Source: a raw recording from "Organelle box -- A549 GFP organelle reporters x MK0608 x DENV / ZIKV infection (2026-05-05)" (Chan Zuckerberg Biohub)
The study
Live A549 human lung adenocarcinoma cells carrying one GFP organelle marker and one mCherry virus reporter are imaged in 3D every 6 h on a spinning-disk confocal, with or without dengue or Zika virus, and with MK-0608 (an inhibitor of viral genome replication) or its solvent DMSO.

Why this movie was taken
It is one of 10 fields of Zika-infected, DMSO-treated cells in well G4; the comparison wells with this marker are uninfected, with DMSO (G2) or MK-0608 (G3). Nobody chose it for its content. Top left: GFP-G3BP1, a stress-granule marker (maximum projection, perhaps not the cells' whole depth). Top right: label-free phase, one plane. Bottom left: mCherry pAL17, a Zika translocation sensor; from general knowledge, such sensors are anchored in the endoplasmic reticulum and enter the nucleus once cut by the viral protease. Bottom right: merge, GFP green, mCherry magenta. Four frames at 0, 6, 12 and 18 h after the first; filming began a few hours after virus addition, dose not given. 0.353 µm per pixel; fixed contrast, gamma 0.7; bright parts can saturate; no bleaching, drift or focus correction. Cells can move, divide or detach unseen between frames.

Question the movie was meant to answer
Do the distributions of G3BP1 and of the Zika sensor, and the cells' shape and number, change over 18 h, and in which cells?

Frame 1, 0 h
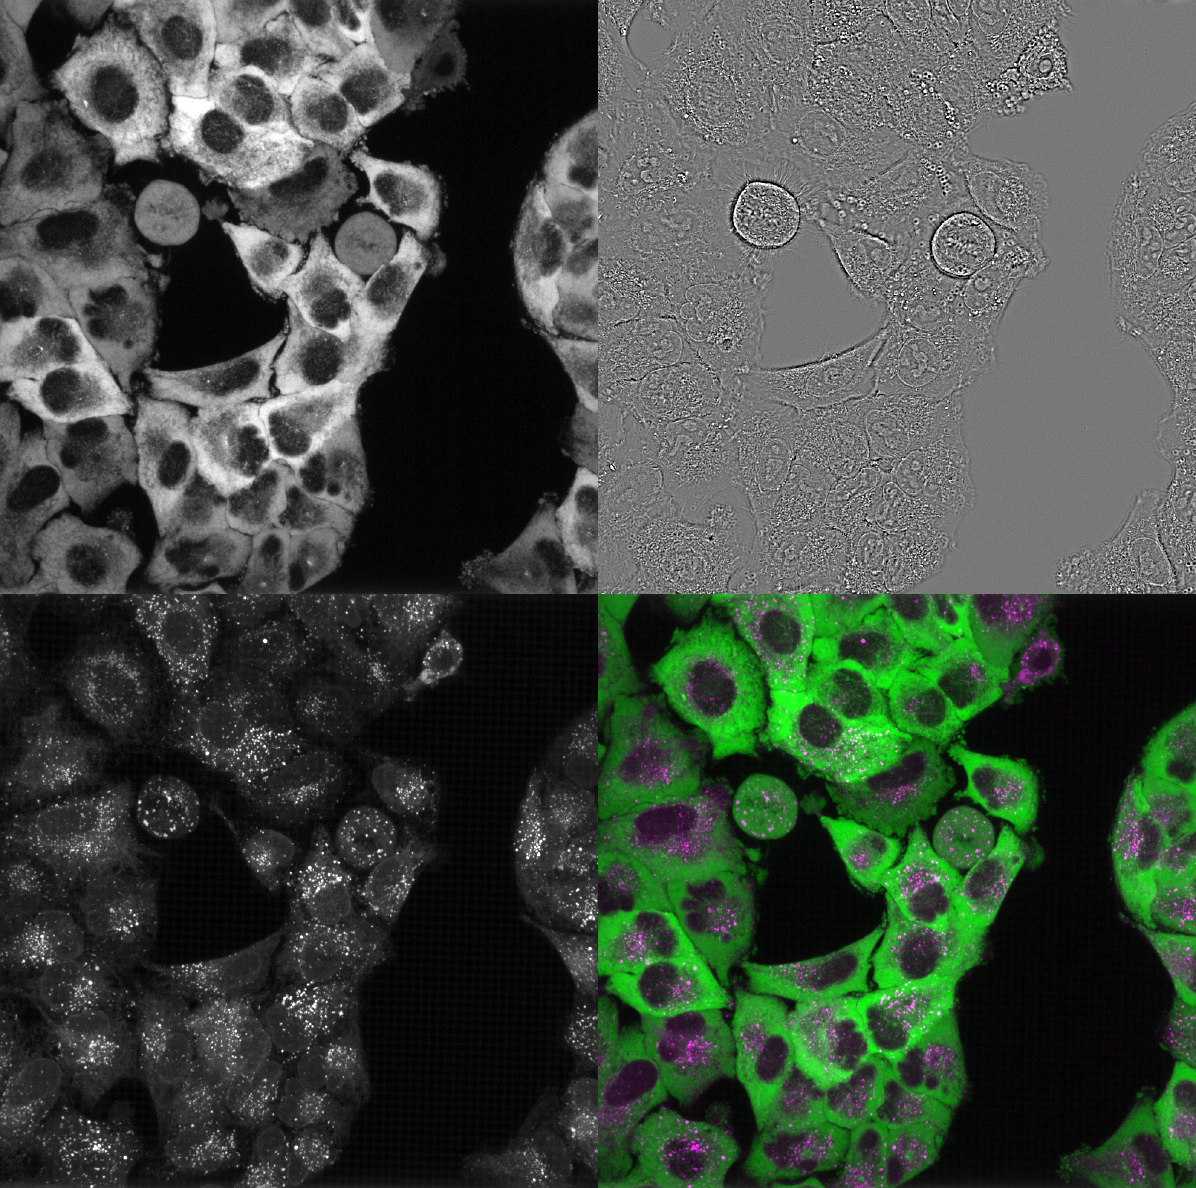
These A549 cells are lung epithelial cells growing as spread sheets with open gaps between them. G3BP1 is an RNA-binding protein that normally stays dispersed in the cytoplasm; when translation initiation stalls, it condenses with mRNA into stress granules. In other work, flaviviruses including Zika often interfere with that assembly. Zika replicates on remodelled endoplasmic reticulum, where its protease should cut the sensor and free mCherry to enter the nucleus. With only DMSO present, replication is unrestrained, so the movie asks which cells show cleavage, granules or damage.

At this point the cells look largely unstressed. G3BP1 is smooth through the cytoplasm and excluded from nuclei, with no clear stress granules, though its level varies between cells, probably through unequal expression. The sensor remains outside the nuclei, in faint reticular signal, some nuclear rims and many perinuclear puncta. Those puncta may be mCherry accumulating in lysosomes, since it resists acid and proteolysis, so they are not evidence of infection. Two rounded cells are in mitosis: G3BP1 fills each one with no nuclear exclusion, and phase shows a bar, probably the metaphase plate. Several interphase nuclei are lobed. One small, granular cell at the sheet's edge has little G3BP1 and may be unhealthy.

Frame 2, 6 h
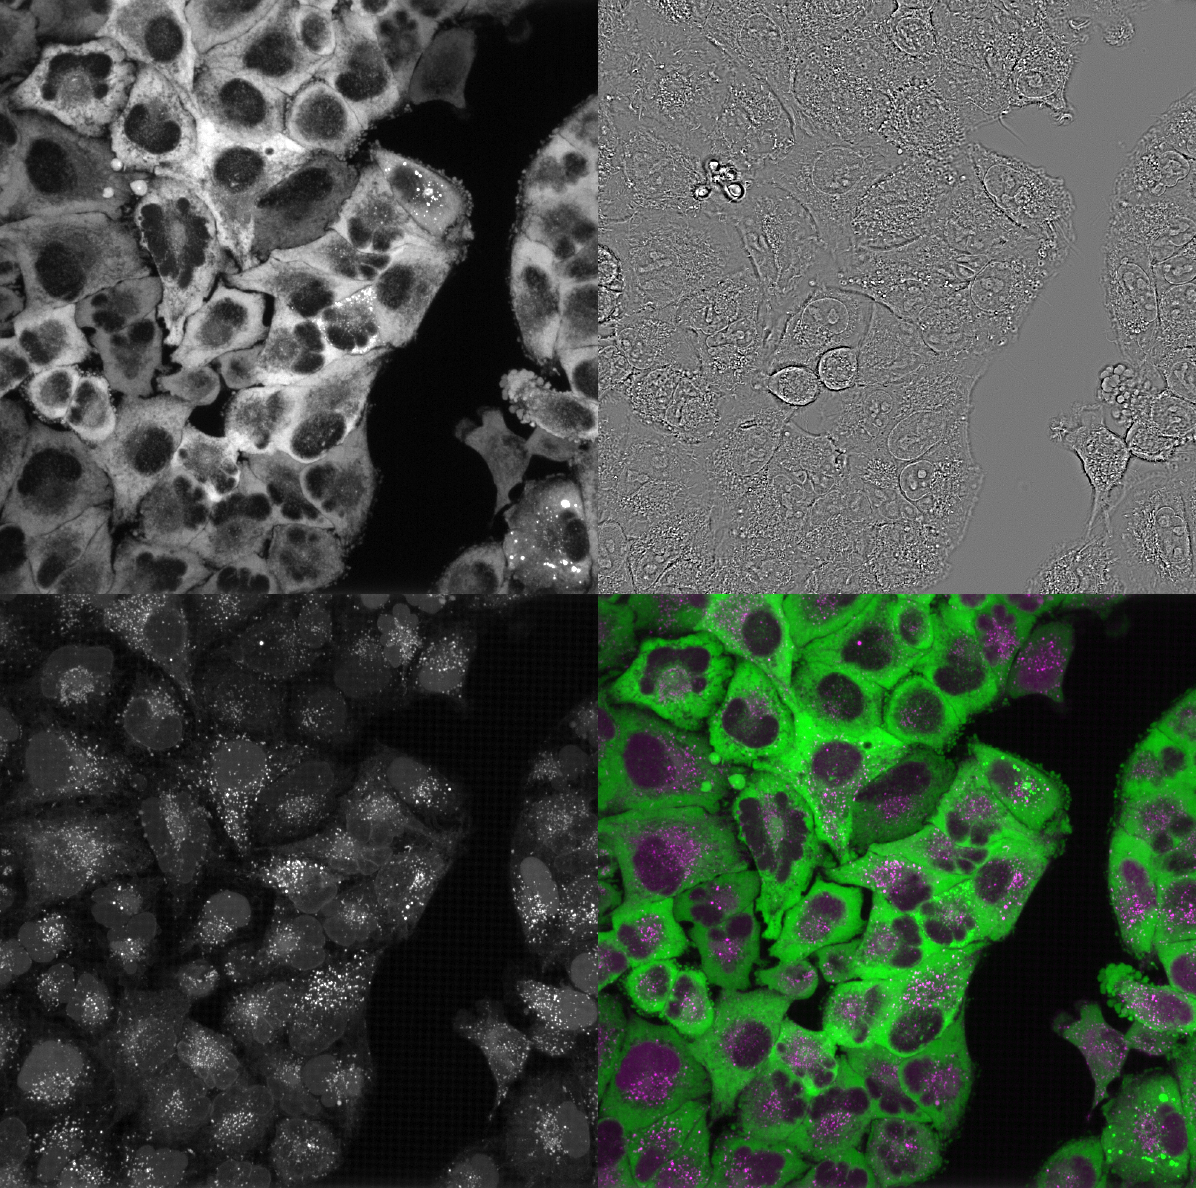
Zika protease now appears active in a minority of the sheet. The mCherry sensor, no stronger in nuclei than around them at 0 h, has become clearly nuclear in roughly a third of cells, as expected once cleavage frees it from the ER. Most nuclei are still sensor-poor or only slightly filled, so timing differs between cells. Several nuclei are kidney-shaped or deeply lobed around a juxtanuclear zone, and one that looked oval at 0 h is probably now a horseshoe. In other work, Zika's ER compartment dents the nucleus into a bean (PMC8699624). Lobed nuclei are also common in this study's uninfected A549 cells, however, so lobing here or at 0 h does not by itself identify infection.

G3BP1 stays diffuse in most cells with a nuclear sensor, consistent with viral suppression of stress granules, though perhaps they simply lack a trigger. In a few cells it has condensed into bright foci distinct from most sensor puncta, probably stress granules or a related RNA granule; at least one of these cells still has a sensor-poor nucleus.

The central gap has nearly closed through spreading or movement. Beside what remains of it, two small rounded cells touch, each clearly narrower than the mitotic cells at 0 h, with re-formed, sensor-poor nuclei. They are probably new daughters, so division was completed during this interval, though perhaps not by the two cells seen then. One cell blebs, and round fragments suggest a death, but most cells remain attached.

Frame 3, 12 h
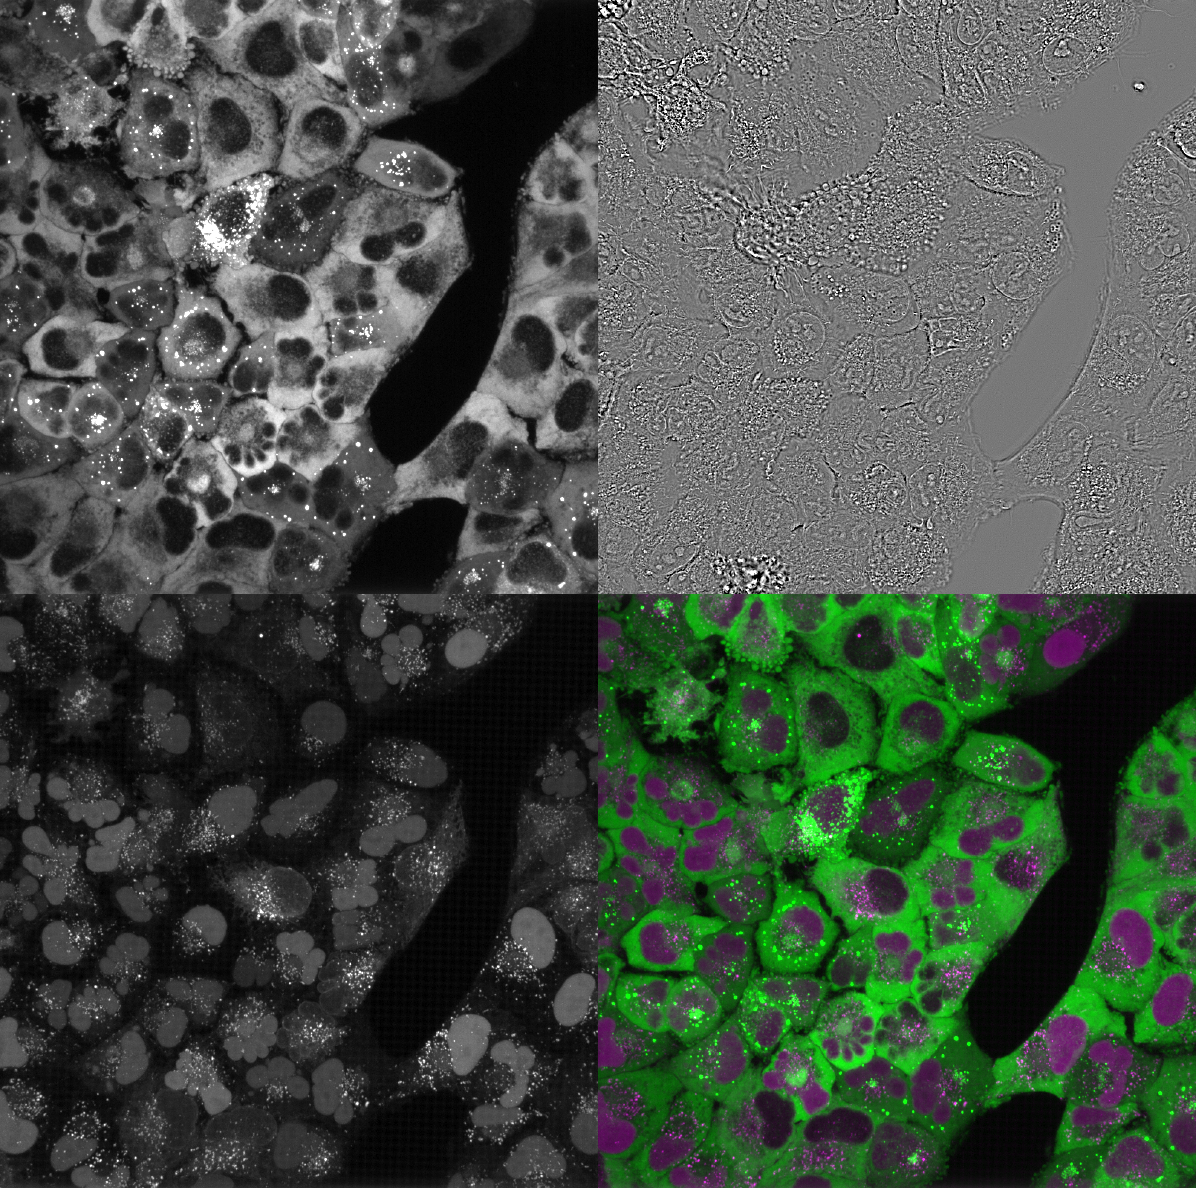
Zika protease activity and G3BP1 condensation have both spread sharply. The sensor is now clearly nuclear in a little over half the cells and brighter there, so more cells have cleaved it since 6 h and free mCherry is accumulating. G3BP1 foci per unit of cell area have risen about 2.5-fold, mostly in cells whose nuclei already contain sensor. Rounded foci are scattered through their cytoplasm, often with a tight cluster in a juxtanuclear zone that lobed nuclei fold around.

The foci may be stress granules: in other work Zika infection of A549 cells activates PERK and phosphorylates eIF2α, which stalls translation (PMC13288479). They may instead be RNase L-dependent bodies, the small punctate G3BP1 granules that double-stranded RNA induces in A549 cells (PMC7008361); G3BP1 alone cannot separate them. The juxtanuclear zone may hold viral replication membranes, but G3BP1 was not enriched in replication organelles in another study of infected A549 cells (PMC10830107), so the cluster need not be bound to viral RNA. About half the cells with filled nuclei still have smooth G3BP1 or very few foci, so protease activity alone does not trigger condensation, and the suppression I suggested at 6 h is at most partial or temporary.

Nuclear lobing has not clearly become more common since 6 h. Damage is appearing: one cell is packed with bright G3BP1 aggregates beside a heavily vesiculated patch in phase, and another has retracted into a ragged shape. Most cells remain attached, and the facing sheets have joined across part of the gap.

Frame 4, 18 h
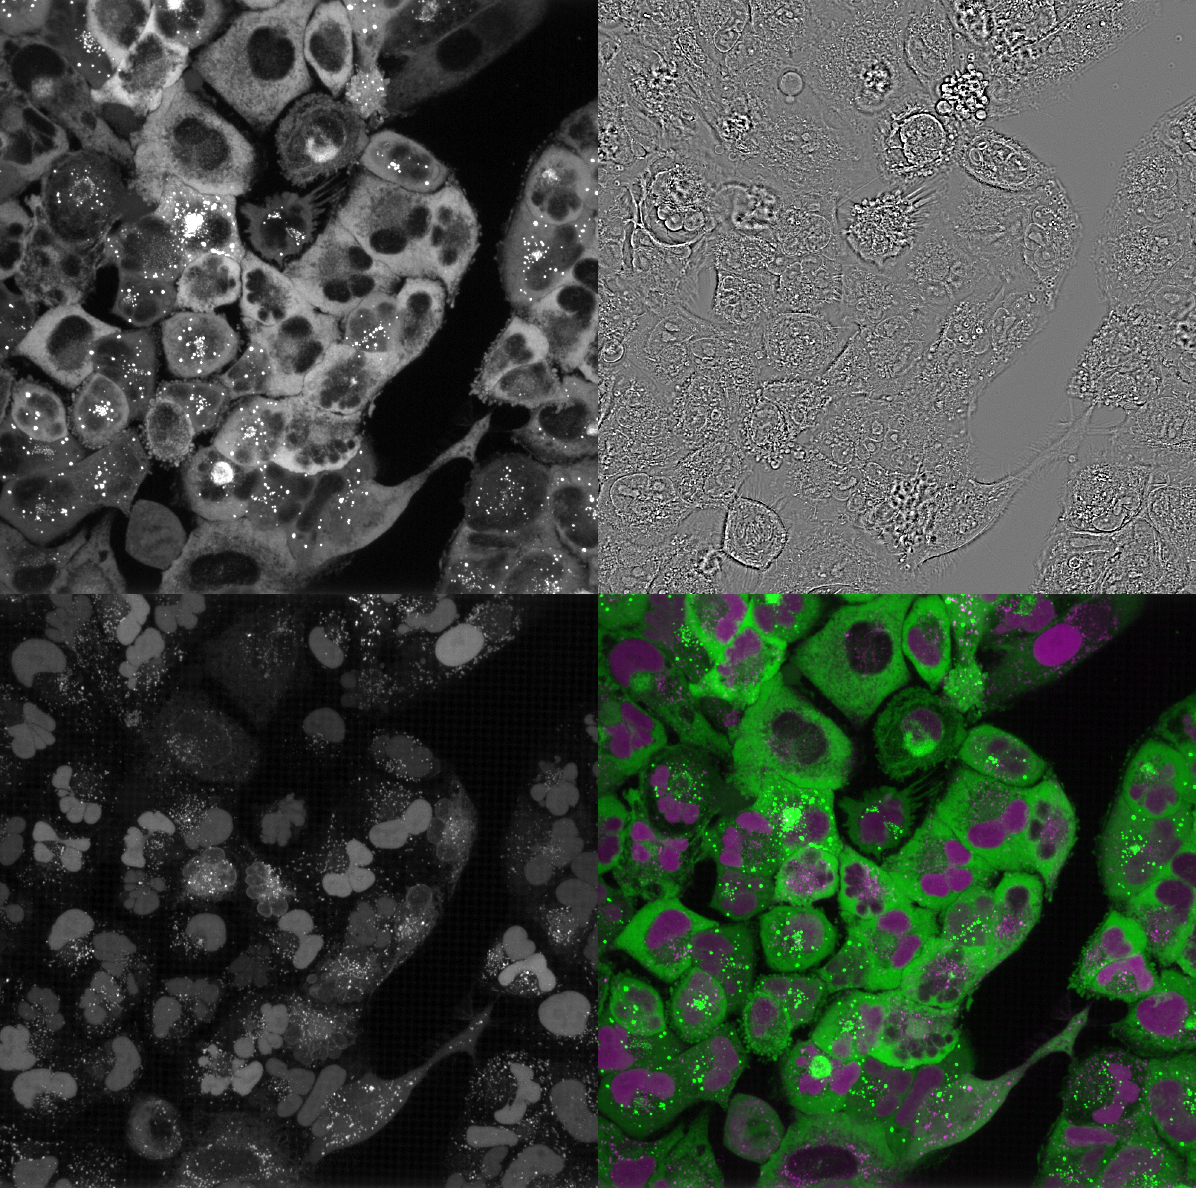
The infected sheet is now losing cohesion, probably from late cytopathic effects of Zika. Cells have pulled apart, opening new spaces inside the sheet, and the bridge across the gap has thinned to one drawn-out process. One cell has shrunk to a spiky shape trailing retraction fibres; it is probably the dim, focus-bearing cell with nuclear sensor that lay next to the aggregate-filled cell at 12 h, so cleavage, condensation and retraction can follow one another in a single cell. Others have blebbed margins, and vesiculated clumps in phase are probably dying cells or debris. Most cells are still attached.

The sensor is nuclear in about two-thirds of cells and brighter again. G3BP1 foci persist in many of them, without clearly spreading to more. The aggregate-filled cell from 12 h has probably survived and now holds a large central mass of G3BP1. In another cell with a lobed nucleus, probably the one with a bright juxtanuclear patch at 12 h, G3BP1 is now a compact mass. Others with strongly lobed, sensor-filled nuclei still have smooth G3BP1, so condensation remains uncoupled from protease activity.

A few large cells serve as internal controls: their nuclei are sensor-poor and their G3BP1 is smooth, so they are probably uninfected or at an early stage. Some strongly lobed nuclei are sensor-poor too, as lobed nuclei are in uninfected wells. One rounded cell with G3BP1 throughout may be in mitosis, suggesting that division has not stopped everywhere.

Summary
Zika copies its genome on remodelled ER, where its protease should cut the ER-anchored sensor and release mCherry to the nucleus. Over 18 h this sheet of A549 cells behaved like an infection advancing unevenly. At 0 h, the cells kept the sensor outside their nuclei and G3BP1 smooth; two were in mitosis and several had lobed nuclei. By 6 h, mCherry was clearly nuclear in about a third of cells, a few had G3BP1 foci, and a pair of probable new daughters had appeared. By 12 h, the sensor was nuclear in over half the cells and foci were widespread, either stress granules formed as translation stalled or the related RNase L-dependent bodies. That weakens my early idea of lasting suppression. By 18 h, foci persisted while some cells blebbed, shrank or pulled apart beside vesiculated, probably dying material. Other cells kept smooth G3BP1 despite nuclear sensor, and a few large cells kept sensor-poor nuclei. Protease activity, condensation and damage therefore did not advance in step, although one cell probably passed through all three.

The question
The movie answers this partly. The sensor shifts to nuclei from 6 h, most steeply between 6 and 12 h, and is nuclear in about two-thirds of cells by 18 h. Bleaching cannot explain that rise, and three uninfected fields, two with DMSO and one with MK-0608, show no such shift. G3BP1 condenses in a few cells at 6 h and many at 12 and 18 h, mostly in cells with nuclear sensor; the uninfected fields show no comparable rise in foci, and another infected field from this well repeats both changes. Zika infection is therefore the likely cause, though each condition has only one well. Shape changes are clearest as retraction and blebbing at 18 h. Nuclear lobing is not a reliable sign, because it is common without infection. Cell number is unresolved: cells move across the field edge, deaths and divisions fall between frames, and no mass loss is evident.

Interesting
1. Deep nuclear lobing and sensor cleavage do not match: some strongly lobed nuclei stay sensor-poor at 18 h, and uninfected A549 cells here also have many lobed nuclei. Lobing is probably largely a trait of these cells, with Zika perhaps deepening it in some. I am fairly confident it is not specific. Follow single cells at shorter intervals with a nuclear label, and stain for NS3 and dsRNA.

2. G3BP1 takes two forms: scattered foci and, in a few cells, a compact juxtanuclear mass (12 and 18 h). The foci could be stress granules or RNase L-dependent bodies, which in A549 cells resist ISRIB when induced by dsRNA (PMC7008361). The masses could be viral RNA assemblies, aggregates in dying cells, or material caught in the aggresomes that Zika induces in A549 cells (PMC13288479). I am moderately sure the forms differ. Test RNase L-knockout cells and ISRIB, and co-stain for PABPC1, vimentin, dsRNA and NS3.

3. Perinuclear mCherry puncta become sparser: per cell area they fall by about a quarter over 18 h here and by almost half in another infected field, but by no more than about 15% in three uninfected fields. Bleaching alone is therefore unlikely. Cleavage may divert the sensor from lysosomes, or the virus may reduce ER-phagy: NS2B3 cuts the ER-phagy receptor FAM134B in other work (PMC13392929). Confidence is moderate for the loss and low for its cause. Use a lysosomal dye and a cleavage-resistant sensor.

